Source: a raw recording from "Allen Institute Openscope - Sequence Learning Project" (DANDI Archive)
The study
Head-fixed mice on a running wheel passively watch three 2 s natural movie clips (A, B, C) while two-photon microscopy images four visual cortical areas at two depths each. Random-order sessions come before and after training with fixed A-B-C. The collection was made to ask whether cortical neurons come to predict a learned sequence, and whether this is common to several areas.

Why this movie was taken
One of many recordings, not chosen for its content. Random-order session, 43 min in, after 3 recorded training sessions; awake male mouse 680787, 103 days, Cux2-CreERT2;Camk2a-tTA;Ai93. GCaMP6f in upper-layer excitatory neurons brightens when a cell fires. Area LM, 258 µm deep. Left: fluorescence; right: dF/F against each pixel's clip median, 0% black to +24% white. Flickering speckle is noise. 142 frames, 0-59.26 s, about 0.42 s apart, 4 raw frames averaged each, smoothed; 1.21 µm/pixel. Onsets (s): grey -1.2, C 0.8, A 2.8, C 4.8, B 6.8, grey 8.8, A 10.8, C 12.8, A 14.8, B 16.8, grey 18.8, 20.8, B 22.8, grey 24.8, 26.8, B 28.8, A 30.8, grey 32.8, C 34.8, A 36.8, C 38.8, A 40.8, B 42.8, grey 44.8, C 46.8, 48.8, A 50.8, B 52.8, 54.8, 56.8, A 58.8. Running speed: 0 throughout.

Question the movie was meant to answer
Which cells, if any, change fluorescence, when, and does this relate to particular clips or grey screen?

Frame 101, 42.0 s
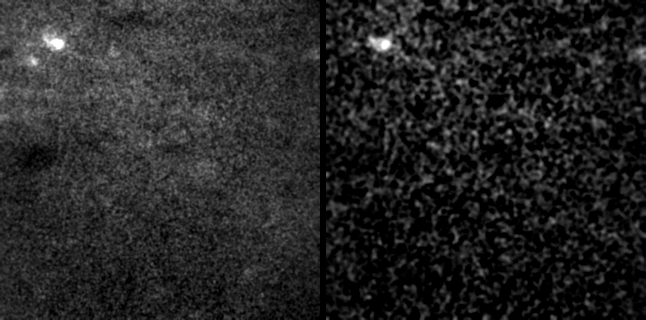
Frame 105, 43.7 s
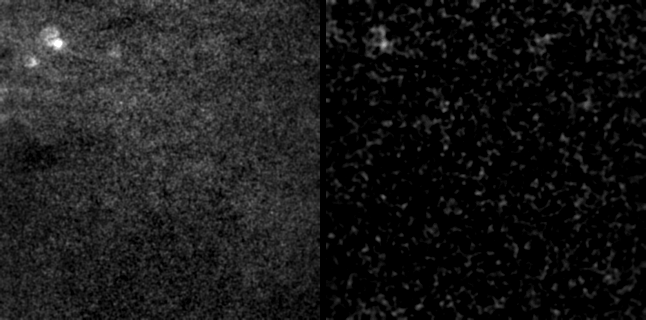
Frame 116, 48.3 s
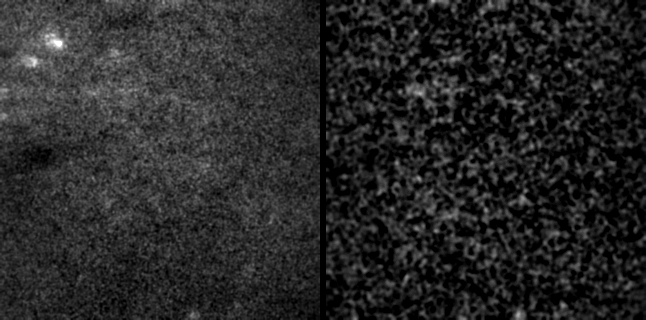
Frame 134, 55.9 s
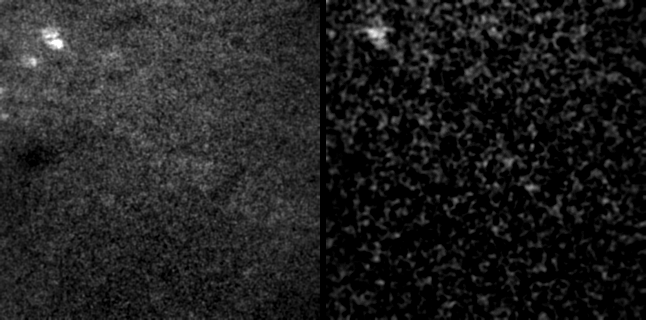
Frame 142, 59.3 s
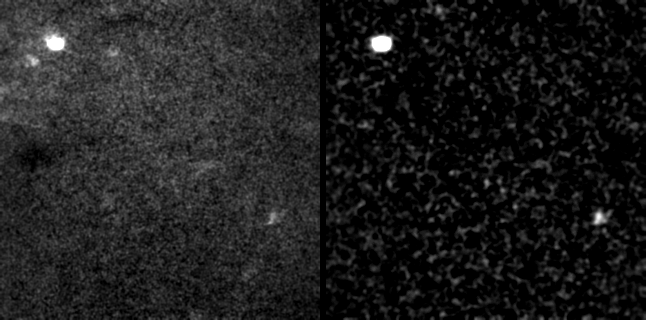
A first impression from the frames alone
One neuron's calcium splits by compartment: dendrites light up once and clear, while the soma stays saturated for 2 s and into the next clip. Seen: the soma saturates dF/F by 57.2 s together with branching dendrites. Per the notes the distal branches are gone by 58.0 s and the proximal ones almost entirely by 58.4-58.8 s, yet the soma is still saturated at 59.3 s, after B has given way to A. The same soma's saturating event at 55.5 s fell to a weak rise by 55.9 s, so slow sensor decay in this cell is a poor explanation for the plateau. Inference: either the cell kept firing, in which case back-propagating spikes no longer kept the dendrites visibly bright, or one regenerative dendritic event loaded the soma with far more calcium than the clipped display shows. These make opposite predictions. Unhealthy excitability in a cell with high resting fluorescence is a third possibility.

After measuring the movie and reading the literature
Big calcium burst clears faster from dendrites
After an unusually large burst of activity, the calcium signal in a mouse visual-cortex neuron's fine branches faded within about a second while its cell body stayed bright, and the same was seen in 4 of 5 such bursts that could be measured, one of them very probably in the same neuron two days earlier.

Untested first: the somatic core is clipped throughout, the frames are 0.42 s apart, and there is no spike record. What triggered the burst, and why the soma clears slowly, are therefore inference.

What is seen is that one bright neuron in a corner of this LM field has an unusually large calcium event near the end of the clip, and its dendrites and soma then part company. Dendrites in every direction brighten with the soma at 57.2 s, peak together with it at 57.6 s, and are at or near noise from 58.4 s. In rim pixels that never clip, the soma falls from 380 to 154 units over 1.7 s while the proximal dendrite falls from 357 to 2. Choosing the rim pixels on a different frame gives the same values. The left neighbour and static background do not change, which argues against a focus shift.

Three parts of the reader's account need repair. The 'saturated' soma is declining behind a +24% display ceiling. The blob at 55.5 s is two touching neurons, though the lower one had its own small, fast-fading event. And dendrites do not light only once: they rise with small events too, too faintly to see.

Dendrites fell faster than the soma in 4 of 5 measurable bursts, in four movies including this one; a fifth was weak and two more could not be measured. One of the four, two days earlier, is very probably the same neuron, and it began during clip A, so nothing ties the event to clip B.

Of the two readings offered, one large load fits better; I put it at about 0.6. The dendrite/soma ratio is 0.50 in small events but 0.05 late in this one, so firing strong enough to hold the soma, with ordinary back-propagation, should have shown in the dendrites. In other6 a second somatic rise did re-light them. Two results go against me. This cell's small events fade within a frame, so the slow tail needs a load-dependent decay that I did not show. And in the earlier session the soma rises again with no dendrite signal, at about 2 sd. Some residual firing is therefore not excluded.

No paper of this dataset was found, and the record text read does not mention it. Slower somatic than dendritic GCaMP kinetics are stated for layer 5 neurons in PMC6974354 and expected from cytosolic volume in PMC6664352. Only the cell type, area and recurrence are new. It is a neat but ordinary example.

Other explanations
1. Continued somatic firing with little dendritic loading (0.25 as the main cause). For: somatic tail much slower than small events; somatic rises in other4 without dendrite signal (about 2 sd, and the neighbour above may contribute). Against: small events of this cell carry dendrite signal, and the somatic rim falls without renewed rise in the main movie.
2. Regenerative dendritic event as the trigger. Not testable: soma and dendrites rise in the same frame (137) and peak at 138. Not exclusive of the best explanation.
3. Unhealthy or epileptiform cell (0.1, not exclusive). For: high resting brightness, in both sessions; 1/7 mice of this genotype had epileptiform events. Against: those are brief and cover large areas; here the left neighbour does not brighten.
4. Display clipping. It made the 'plateau', but the difference in decay survives in unclipped pixels.
5. Focus or motion shift (<0.05): static field and neighbour unchanged.
6. Response to clip B: one event, and the event two days earlier began near 52.1 s during clip A; not testable.

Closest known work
Nearest: PMC6974354 (opened): V1 layer 5 neurons, GCaMP6s. States that rise and decay kinetics were slower in the soma than in the dendrites, attributes differing decay to compartment buffering, and finds dendritic events tightly coupled to somatic ones. Same: compartment difference and coupling. Differs: layer 5 apical dendrites in V1. Left as new: only the setting (upper-layer cells in LM and PM, in-plane dendrites, GCaMP6f) and the recurrence in what is very probably one neuron after two days.
PMC6664352 (opened): review. Proximal dendrite calcium decays in about 70 ms, and the soma should be about 150% of that because of its larger volume. Same direction; the difference here is larger.
PMC8060029 (opened): paired spikes and GCaMP6 in this same line; bursts of more than 5 spikes excluded, so it does not calibrate this event.
PMC5604087 (opened): epileptiform events in GCaMP6 lines; broad in area, unlike this.
PMC9795003 and PMC12929537 (not opened, search openings only): faster dendritic calcium signals in cultured neurons; compartment-specific spike-evoked calcium in human layer 2/3.

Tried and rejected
Could the processing have made it? Averaging 4 raw frames hides steps shorter than 0.42 s and so could hide brief renewed firing; clipping made the apparent plateau; the clip median and fixed contrast cannot make dendrite and soma fade at different rates; the excerpt ends at 59.26 s, before the somatic tail ends. Smoothing spreads soma light into the rim, and rim pixels may include out-of-focus dendrite, which would make the early somatic fall look too fast.
Dendrite masks were chosen on a bright frame, which inflates that frame's value; the late and small-event values are free of this.
Rejected: censored Gaussian fits of the clipped soma (degenerate); clipped core values; a rim set with 20% clipped pixels in frame 138, replaced by never-clipped sets. The first script failed on an import.

